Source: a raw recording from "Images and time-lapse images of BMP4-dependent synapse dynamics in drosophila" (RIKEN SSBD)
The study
The authors image cultured mouse hippocampal neurons expressing BMP4-EGFP, a tagged secreted signalling protein, with either a dense-core vesicle marker or a presynaptic marker, to follow where BMP4 sits and moves in axons.

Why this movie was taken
It is one of the fast recordings pairing BMP4-EGFP with NPY-mCherry (neuropeptide Y, a dense-core vesicle marker), in an axon at 12 days in vitro. Three stacked panels show the same field: top, BMP4-EGFP (grey); middle, NPY-mCherry (grey); bottom, merge (BMP4 green, NPY magenta, overlap white). Single confocal plane, both channels scanned at once; 301 frames, 0.508 s apart, 0 to 152.5 s; 0.207 µm per pixel, each panel 106 x 17 µm. No stimulus or drug is recorded, and the direction of the cell body is unknown. Light smoothing and fixed contrast per channel; no time averaging, drift or bleach correction. Whole-field brightness fluctuates, background included, probably for technical reasons such as focus drift. The recording was not chosen for a particular event and may be uneventful.

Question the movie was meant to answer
Where is BMP4-EGFP along the axon relative to NPY-mCherry, and how, if at all, do the two signals move over time?

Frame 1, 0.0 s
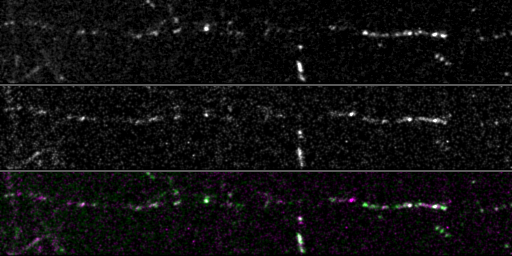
Axons of cultured hippocampal neurons carry BMP4, a secreted signalling protein, here seen as BMP4-EGFP alongside NPY-mCherry, a dense-core vesicle cargo. In neurons generally, such cargo is packed into vesicles at the Golgi, hauled along microtubules by kinesins and dynein, and held at boutons until calcium triggers fusion. The recording asks whether BMP4 shares these carriers and whether the two cargoes travel, pause or part together.

At the outset, both proteins are concentrated in discrete spots, as expected for packaged cargo rather than protein free in the cytosol. The richest store is a beaded axon stretch about 17 µm long, where several spots contain both proteins; a crossing neurite is also strongly loaded with both. The match is incomplete: one end of the stretch is BMP4-rich with little NPY, while an NPY-rich spot with little detectable BMP4 lies 2–3 µm beyond it. Because the channels were scanned together, movement between exposures cannot explain that separation.

The cargoes may therefore be sorted into partly different vesicles, though EGFP dims in acidic lumens more than mCherry does, and some BMP4 could already be outside on the cell surface. Each spot may also be a cluster, since vesicles are smaller than the resolution limit. One frame cannot show which are mobile.

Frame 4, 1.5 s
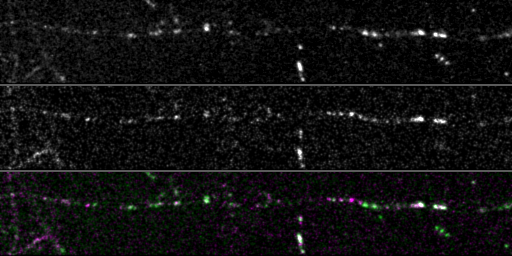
Some of the axon's cargo is already moving while much of it stays put, so the beaded stretch holds travelling carriers as well as stored ones. Within it, a bright spot containing both BMP4 and NPY shifts about 1.7 µm away from the BMP4-rich end in the first half-second, then nearly stops. Both signals relocate together, which suggests shared carriers, although it could have merged with cargo already there.

A fainter, NPY-rich spot seems to go the other way, covering roughly 2 µm per frame into the BMP4-rich end, then emerging beyond it more slowly. If this is one carrier, it moves at 3–4 µm/s, fast but plausible for microtubule motors. Opposite directions would fit kinesin and dynein, but the axon's polarity is unknown.

Meanwhile the BMP4-rich end, its NPY-rich neighbour and the crossing neurite's deposits hold position, probably as docked or captured pools. Their unequal content therefore persists. Nothing here indicates secretion.

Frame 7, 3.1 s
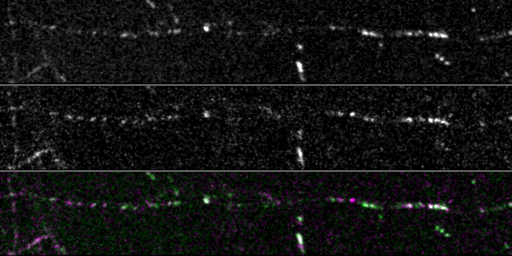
The axon is redistributing cargo within the beaded stretch, and its bright deposit now proves to be a composite. A carrier containing both BMP4 and NPY leaves it and travels away from the BMP4-rich end, advancing about 0.9 µm in each of the first two half-second steps (nearly 2 µm/s), then roughly half that as it closes on the paired deposits at the far end. The signals stay together throughout, strengthening the case for a shared carrier. The pace and direction suggest motor-driven transport, and the slowing may reflect capture, but fusion with those deposits cannot be resolved.

An NPY-rich portion stays behind, about 4 µm away by 3.1 s. This fits the earlier suspicion that the moving spot had met other cargo; overlapping vesicles separating is likelier than one vesicle dividing.

The BMP4-rich end and its NPY-rich neighbour remain in place, so their mismatch is stable. The earlier fast NPY-rich spot can no longer be followed confidently among the faint neighbouring spots.

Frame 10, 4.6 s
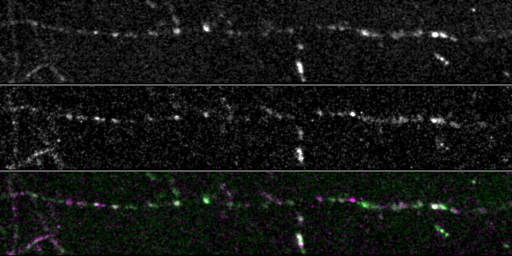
The far-end deposits now both receive and release cargo, so they behave less like a fixed store than a stopping place. The carrier seen arriving earlier creeps on less than 1 µm and its BMP4 and NPY blend with the neighbouring deposit, consistent with capture or crowding. Meanwhile the opposite side of the cluster draws out, and by 4.6 s a faint, relatively NPY-rich portion containing some BMP4 has separated, advancing about 2 µm at 1–1.5 µm/s. It is probably a motor-driven carrier, and a different one from the arrival, which is still bright on the near side as the far side pulls away.

The NPY-rich portion previously left behind does not stay parked: it backs toward the BMP4-rich end by nearly 2 µm, fading and spreading in both channels. Dispersal of clustered vesicles or focus drift explains this as well as secretion would.

Farther along the axon, a faint carrier holding both proteins runs about 1.5 µm into a resident mixed spot beside a joining neurite, so the brightening there is an arrival rather than new local cargo. The mismatched BMP4-rich and NPY-rich neighbours remain in place.

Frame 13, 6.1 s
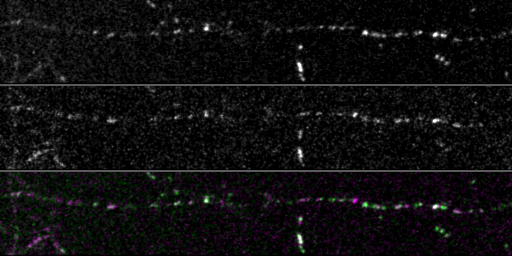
The axon is moving small amounts of cargo while its larger stores hold. The faint mixed carrier that had reached the spot beside the joining neurite does not stay: both signals emerge on the other side and run on toward the long-lived bright spot, about 3 µm by 6.1 s at roughly 2 µm/s, while the resident spot remains. A brief overlap there was a carrier passing through, and the shared run supports co-packaging. At the loaded stretch, the released NPY-rich portion advances about 0.7 µm more and stalls, as cargo does when motors disengage or it is captured.

On the far side of the joining neurite, an apparent NPY-rich carrier covers roughly 3 µm, leaving faint BMP4 behind and meeting a mixed spot that shifts about 1 µm toward it. This favours partly separate carriers, though the spots are faint enough to confuse.

The cargo that had faded within the stretch now resolves into two lots backing toward the BMP4-rich end at different speeds, the leading one at about 1.7 µm/s. Splitting, with focus drift, therefore explains the fading better than secretion. The BMP4-rich end is fixed, while its NPY-rich neighbour creeps about 0.5 µm closer.

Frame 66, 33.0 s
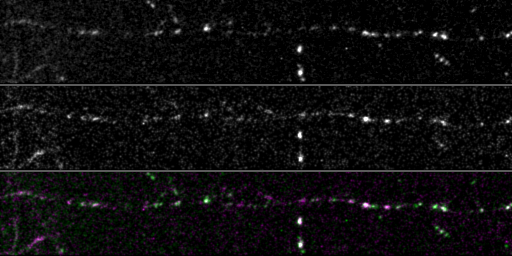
The axon carries BMP4 and NPY together in both directions, and even its long-lived deposits exchange cargo. The mixed carrier captured at the far-end deposits leaves at about 16 s and runs outward at roughly 0.8 µm/s, covering about 5 µm of that path from 26.9 to 33.0 s. Near 28 s it passes a resident mixed spot and a BMP4-richer carrier coming back at about 1.7 µm/s, which reaches the far-end deposits by 32.5 s. Opposing motor-driven carriers explain this, with kinesin and dynein favouring opposite directions. Both signals stay together in the outward carrier, strong evidence for co-transport, though it could contain several vesicles.

The mismatch at the BMP4-rich end was temporary because its NPY-rich neighbour moves: it slides about 2.5 µm into that end, most of it between 24 and 26 s. NPY there roughly doubles while BMP4 hardly changes, as expected if a separate NPY-rich vesicle or cluster parks beside a resident BMP4 store. Overlap does not prove fusion.

On the crossing neurite, a compact mixed carrier crosses from the larger deposit to the smaller between about 18 and 20.5 s, and BMP4 in the smaller deposit about doubles. In contrast, a side row of BMP4-rich, NPY-poor spots stays put, consistent with a separate, anchored or surface pool.

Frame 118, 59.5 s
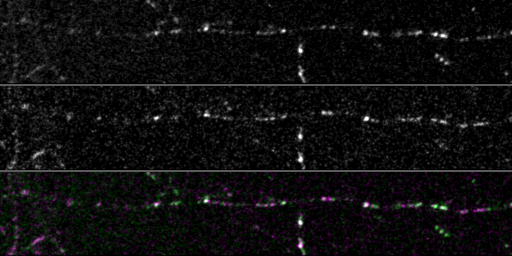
The axon keeps moving cargo between sites that stay occupied, and one BMP4-rich carrier shows how far a single run can reach. It comes past the joining neurites, slows there until about 44 s, passes the long-lived BMP4-rich spot at about 49 s, and covers about 10 µm toward the crossing neurite from 53.4 to 59.5 s, averaging 1.6 µm/s. It carries some NPY, and behind it a line of mixed and NPY-rich spots about 6 µm long forms. That fits motor-driven carriers with different cargo ratios sharing a track.

The long-lived spot stays put, and its NPY is about a quarter higher from 49 s on, so passing cargo may have lodged there. The loaded stretch's former BMP4-rich end still holds both proteins, so its change in content has lasted. Beyond the far-end deposits, NPY-rich cargo with weaker BMP4 now occupies axon that held little.

The crossing neurite's deposits exchange cargo rather than act as anchored pools: a mixed portion edges out of the larger one at about 45 s, waits, then runs some 2.5 µm into the smaller by 52.5 s, BMP4 and NPY together. Only the NPY-poor side row stays fixed. None of this demonstrates secretion.

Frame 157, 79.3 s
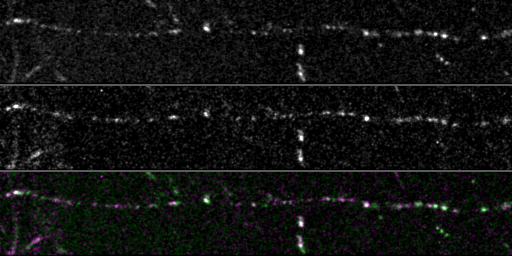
The axon sends a BMP4-rich carrier right through its stores while a strongly loaded carrier arrives from outside the field. The BMP4-rich carrier, with weaker NPY, runs about 40 µm at roughly 2 µm/s: it crosses the former BMP4-rich end at about 67–68 s and the far-end deposits at about 75 s without stopping, then goes about 5.5 µm farther outward from 76.2 to 79.3 s. BMP4-rich cargo can therefore be mobile as well as parked, carriers differ in cargo ratio, and an occupied site does not capture everything that passes.

At the opposite end of the field, a bright spot containing both BMP4 and NPY enters at 76.2 s, advances at roughly 1.6 µm/s, meets cargo already there and stalls by 77.8 s. This fits motor-driven co-transport followed by a pause or capture. Mixed and NPY-rich spots line about 30 µm of axon on the far side of the joining neurites by 73.2 s; cargo was already there, and sharper focus may account for part of the gain.

The long-lived spot keeps its BMP4 and most of the extra NPY it gained, so that cargo has not simply moved on. The crossing neurite's deposits and the side row remain in place.

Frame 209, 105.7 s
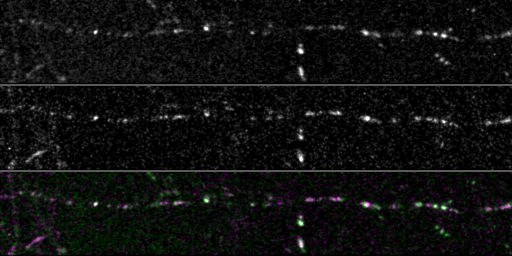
The axon has moved on the loaded carrier that stalled near the field edge, so that stop was a pause rather than lasting storage. The carrier sits nearly still for about 9 s, restarts at about 87 s and runs about 10 µm in 8 s, at 1.3 µm/s, with BMP4 and NPY together. It then halts for about 5 s among other mixed spots, dimming briefly, and from about 101 s a bright compact spot with both proteins leaves the same place. This is most simply the same carrier: the strong deposit travelled off largely whole rather than dispersing into small carriers.

From 101.2 to 105.7 s it covers about 3.5 µm toward the joining neurites. It starts at over 1 µm/s, nearly halts between 102.7 and 103.7 s, then resumes. This stop-and-go pattern fits motors detaching or meeting obstacles, and the shared moves and pauses are strong evidence for co-transport, though the carrier may be a cluster of vesicles. NPY dims briefly at 103.7 s but recovers, so this is not release.

By 105.7 s it is about 16 µm from its first stop. The long-lived spot, the crossing neurite's deposits and the BMP4-rich side row persist, so these stores outlast the traffic.

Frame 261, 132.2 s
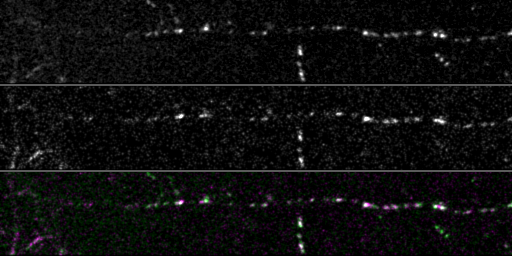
The axon has redrawn its cargo map, bringing cargo into its loaded stretch while the far part beyond the joining neurites thins out. The loaded mixed carrier is one reason: it runs about 10 µm at 1.6 µm/s until about 111 s, then proceeds by short runs and stops, reaching about 5 µm short of the long-lived spot by 132.2 s. Two of its stops, at about 118–123 and 128–130 s, are at places that already held BMP4 and NPY, so resident sites may catch passing carriers briefly. Its two cargoes stay together throughout.

From the crossing neurite's side, several NPY-rich carriers converge on the formerly BMP4-rich end between about 106 and 120 s, at under 1 µm/s. Another pauses just outside that end, then closes the last 2–3 µm and blends into it by about 129–130 s. Between the stretch's two ends, axon that held little at 105.7 s now carries several spots containing both proteins. From the far-end deposits, a mixed portion backs about 1.5 µm into the stretch. Some of this cargo is therefore shuttling locally, probably by brief motor-driven runs and captures.

The crossing neurite's larger deposit now resolves into separate mixed spots, but its total signal is nearly unchanged, so sharper focus explains this better than dispersal. The NPY-poor side row keeps its place.

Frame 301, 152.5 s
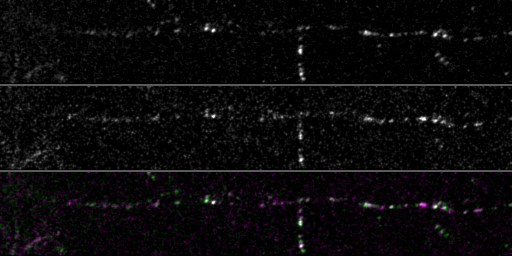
The axon moves BMP4 and NPY in the same direction with different cargo ratios, and the NPY parked at the formerly BMP4-rich end now leaves without its BMP4. At about 141–142 s an NPY-rich carrier pulls out of that end and travels about 11 µm toward the far-end deposits, slowing about 3 µm short of them by 150.5 s. On the clear axon it crosses at 143.8–145.8 s, its BMP4 is no higher than background. NPY at the end falls by about a third while BMP4 there is unchanged. This is the clearest sign that the two stores were side by side, not merged, although weak EGFP in acidic vesicles could still hide BMP4 in the carrier.

Earlier, a broader NPY-rich group with some BMP4 had crossed the stretch at about 0.6 µm/s, blending with the far-end deposits by 146 s. From those deposits, cargo containing both proteins leaves outward at roughly 1.4 µm/s, and BMP4-rich spots stay behind.

Near the joining neurites, the loaded mixed carrier waits about 11 s just short of the long-lived spot, restarts at about 147 s at roughly 1 µm/s, and blends with it by 150.5–151 s. A spot rich in both lies about 1.4 µm beyond by 152.5 s while the resident spot remains, so the carrier probably passed through. The side row persists. Nothing here shows secretion.

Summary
These hippocampal axons carry BMP4 and NPY in mobile carriers that stop, gather and leave again, so local stores persist while their contents change. From 1.5 to 4.6 s a mixed carrier ran at up to about 2 µm/s to the far-end deposits, paused, left at about 16 s and had nearly left the field by 33.0 s. At 24–26 s the NPY-rich neighbour slid into the BMP4-rich end. A BMP4-rich carrier passed the long-lived spot at about 49 s and went on through both ends of the loaded stretch without stopping. A loaded mixed carrier entered at 76.2 s and crossed some 40 µm by runs and stops, apparently passing the long-lived spot by 152.5 s. At 141–142 s NPY-rich cargo left the BMP4-rich end, whose BMP4 did not change. On the crossing neurite, mixed cargo moved from the larger deposit to the smaller at 18–20.5 s and again by 52.5 s. The speeds and stop-and-go runs fit microtubule motors, kinesin and dynein in other axons, but the motors were not identified. The BMP4-rich side row stayed in place, though it dimmed by about a third, perhaps through bleaching or focus. Secretion was not demonstrated.

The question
Largely answered. BMP4 mostly sits in the same axonal spots as NPY and often moves with it: the loaded carrier kept both through several runs and stops over 76 s, which is stronger evidence for common carriers than overlap in one frame. The match is incomplete, with a BMP4-rich carrier crossing the field, an NPY-rich carrier leaving at 141–142 s with no detectable BMP4, and a side row that stayed NPY-poor. Traffic runs both ways. Carriers moving from the joining neurites toward the far-end deposits typically travel at about 1.2–1.4 µm/s; those going the other way are faster, about 2–2.6 µm/s, and relatively richer in BMP4. The movie cannot resolve single vesicles, identify their membranes, define anterograde direction or exclude EGFP dimming in acidic lumens; EGFP brightens 2–3-fold when acidic organelles are neutralised (PMC4474633). Unequal ratios therefore do not prove separate sorting.

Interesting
1. An NPY-rich vesicle or cluster parks beside the BMP4-rich end without mixing. At 24–26 s NPY there doubles as the neighbouring site empties; at 141–142 s NPY-rich cargo leaves again, and BMP4 is steady both times. The arrival and departure are clear; that the same vesicle stayed nearly two minutes is likely but unproven, since other NPY-rich cargo joined. It could be a bouton or a microtubule end. Imaging with bassoon and EB3 would test this.

2. The two directions differ in speed and cargo. In mouse thalamocortical axons NPY organelles move at about 1.5 µm/s anterograde and 1.1 retrograde, and LAMP1 organelles at 2.4 and 1.5 (PMC9718525). The fast, BMP4-rich stream may therefore include endolysosomes, a guess. RAB7 or LAMP1 labelling, with EB3 to fix polarity, would test it; tag swapping and ammonium chloride would test whether pH creates the unequal ratios.

3. The side row keeps BMP4 with little NPY throughout. It could be surface-bound protein or an anchored, distinct organelle. Its fixed position is clear, its identity a guess. Surface anti-GFP labelling without permeabilisation would help.

